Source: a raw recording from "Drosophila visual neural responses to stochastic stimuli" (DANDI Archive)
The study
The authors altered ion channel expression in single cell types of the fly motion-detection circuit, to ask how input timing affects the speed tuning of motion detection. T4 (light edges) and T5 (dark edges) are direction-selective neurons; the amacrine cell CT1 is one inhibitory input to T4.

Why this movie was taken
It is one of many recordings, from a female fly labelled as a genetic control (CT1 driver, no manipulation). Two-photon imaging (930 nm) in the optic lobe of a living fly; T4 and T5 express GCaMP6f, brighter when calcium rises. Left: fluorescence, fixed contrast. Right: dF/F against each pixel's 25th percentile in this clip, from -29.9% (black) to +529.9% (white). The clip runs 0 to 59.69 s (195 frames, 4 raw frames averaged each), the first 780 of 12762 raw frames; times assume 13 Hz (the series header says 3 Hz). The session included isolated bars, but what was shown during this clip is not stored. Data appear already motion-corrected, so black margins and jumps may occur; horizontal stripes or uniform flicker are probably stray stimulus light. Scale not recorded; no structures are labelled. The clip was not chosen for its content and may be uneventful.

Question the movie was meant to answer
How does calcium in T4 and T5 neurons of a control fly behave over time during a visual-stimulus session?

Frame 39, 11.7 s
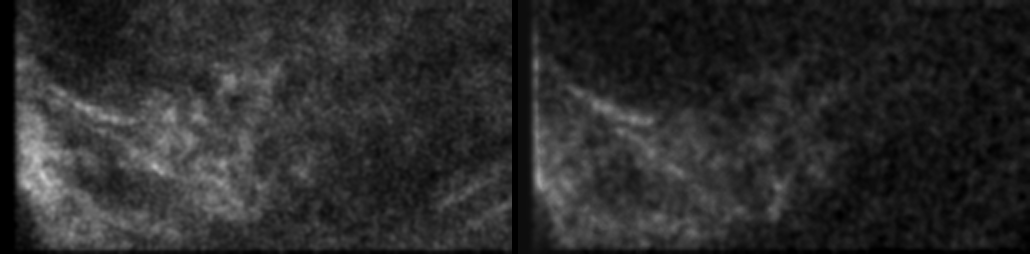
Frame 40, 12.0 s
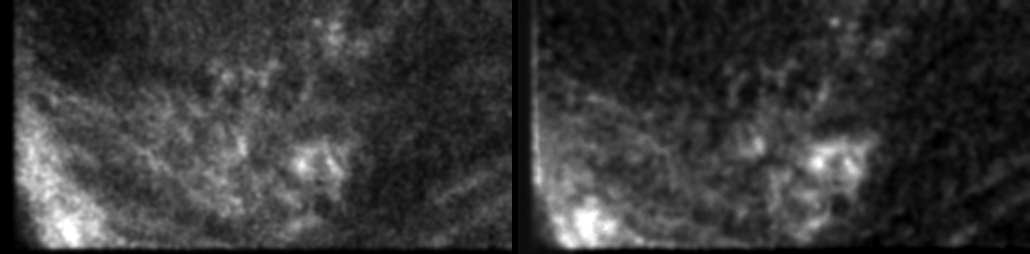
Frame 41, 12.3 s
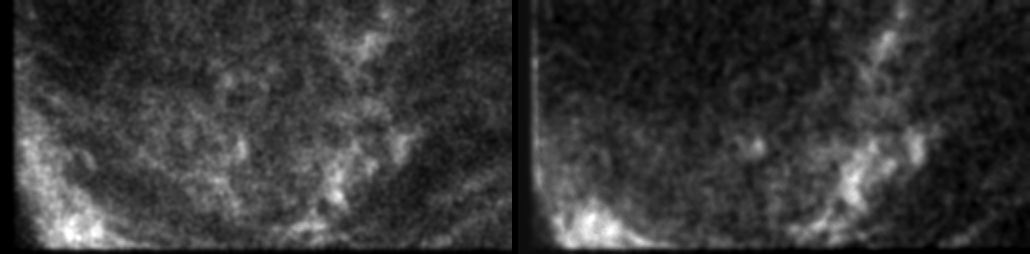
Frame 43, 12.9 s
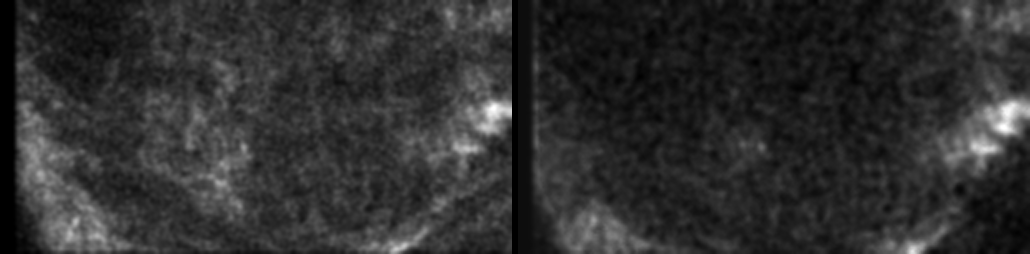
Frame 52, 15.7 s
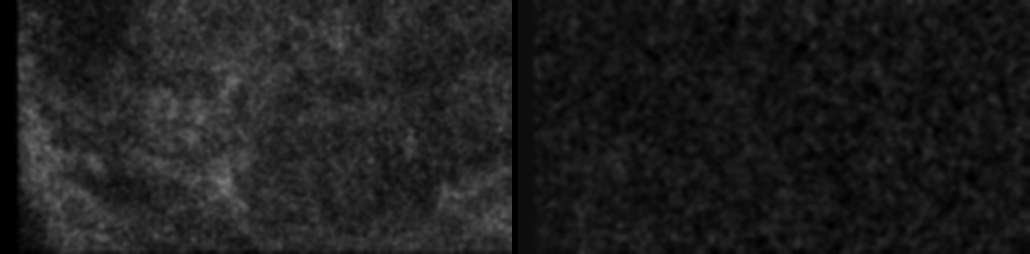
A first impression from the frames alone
Activity order along the corner and margin strip reverses with sweep direction, suggesting a second small map. Seen: before the outward front crosses the middle, the margin strip is raised at 11.7 s while the corner is weaker; at 12.0-12.3 s the corner dominates. In the inward episode the order flips: the corner is bright at 33.8 s with a dark margin strip, saturates at 34.2 s, and by 35.1-35.7 s the margin strip is relatively prominent while the corner fades. The notes describe the corner as rising and fading in place. Inference: this strip may hold its own retinotopic order, perhaps another layer, neuropil or set of neurites, so part of the apparent slow corner recovery could be serial recruitment rather than calcium clearance.

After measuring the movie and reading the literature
Corner strip activity reverses order with sweep direction
In one outward and one inward sweep of activity in a fly's motion-vision centre, a small strip of tissue at the image corner began to light up in opposite orders, which fits a second small copy of the map of visual space but does not prove one.

What could not be tested comes first. The clip holds one strong outward and one strong inward event, in four-frame averages, with no stimulus log and no labels. Repeats and 13 Hz timing were unavailable.

A wave of calcium crosses the image outward near 12 s and inward near 33-34 s. A bright patch at the lower-left corner continues up the margin as a strip. The claim was that the order along it reverses with direction.

For the rise this holds. Ten boxes clear of the margin reach half-rise from frame 38.6 (upper margin) to 39.4-39.7 (corner) outward, and from 112.3 to 110.7 inward; the orders anticorrelate (rho -0.92, with or without registration). Toward the corner, 7 of 9 steps are later outward and 9 of 9 earlier inward. None of 1000 simulations with a shared time course reached that value. Several measurements are weaker: outward peaks coincide at frame 40, a fixed threshold shows no clear outward reversal, and a looser mask gives -0.49 to -0.60. A slow-plus-fast mixture also reproduces the sign, but with spreads far too small.

For the decay it fails. The strip is never more active than the corner, fall times do not reverse, and each small box has its own 2.5-4.3 s tail. Serial recruitment therefore does not explain the slow recovery; its cause is untested.

Is it a second map? Two ordered patches predict that latency folds back between the corner and the main field. It does in 8 of 8 rows outward but 5 of 8 inward here, and in 6 of 8 both ways in another fly of the same genotype. That fly's left-edge patch also reverses (rho -0.58). Of the other four flies, two corners do not show reversal, one has too few pixels, and one reverses at its edge without an identifiable separate patch. A second ordered patch is the best reading, at about 65%, resting on 2 of 6 flies; the curved end of one map is the main rival.

This would be ordinary biology. T4 and T5 have arbors in medulla, lobula and lobula plate and somata in the lobula plate cortex, and visual order is conserved across these neuropils (PMC6797552). Functional retinotopy of T4/T5 terminals is published (PMC8769539). A plane cutting two such regions should show two ordered sweeps. The source paper could not be read. That the waves follow visual motion is inferred, helped by similarly timed events in several flies.

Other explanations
1. Curved end of the one main map (about 15%). For: same left-right sign as the main front; inward fold missing in 3 of 8 rows. Against: fold-back in the other rows, both directions, two flies.

2. Slow ramp plus common fast transient, no map (about 12%). For: reproduces the sign of reversal (rho -0.96), and outward fixed-threshold timing is not ordered. Against: spreads far too small.

3. Amplitude, clipping or dF/F scaling (about 4%). For: up to 80% of a corner box clips at frame 112. Against: inward lead precedes clipping; extra clipping at 90% and 70% of each box's rise leaves rho -0.92 (the 50% test gave no value outward).

4. Frame shift or edge pixels (under 3%). For: 2-3 px shifts in these frames. Against: same with and without registration, away from the margin.

5. Fixed intrinsic delay (under 3%). Against: it would keep the same order both ways.

Processing: four-frame averaging limits precision but should not reverse an order; coarser averaging weakens it. The excerpt allows only one sweep each way. A single optical plane may cut one curved structure twice, which remains possible as rival 1.

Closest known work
Nearest: PMC6797552 (opened, passages). EM of the second optic chiasm: T4 has somata in the lobula plate cortex and arbors in medulla M10 and lobula plate, T5 in Lo1 and lobula plate; visual-field order is conserved across neuropils, with A-P inversion between medulla and lobula. Same: predicts several ordered copies of visual space in T4/T5-labelled tissue. Differs: anatomy, no activity. Left as new: only an activity example of two ordered patches in one section.

PMC8769539 (opened, passages): GCaMP6f in T4/T5 axon terminals with moving ON/OFF edges, retinotopically organised. Same: functional retinotopy in these cells. Differs: lobula plate terminals; no comparison with a second patch in the passages read.

PMC5047565 (opened, passages): lobula plate topographic response areas to motion directions; not time order.

PMC9474608: source, not readable.

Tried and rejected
Peak time as order measure: too coarse (rho -0.26). Fixed 100% dF/F threshold: no clear outward reversal. Fall-time reversal: absent. Serial recruitment as cause of slow recovery: rejected, each small box has the slow tail. Rank correlation as proof of a map: rejected, a mixture gives -0.96. Other epochs of the movie (frames 74-90, 146-162): too little strip signal. Corners of other4 and other6: no reversal shown.

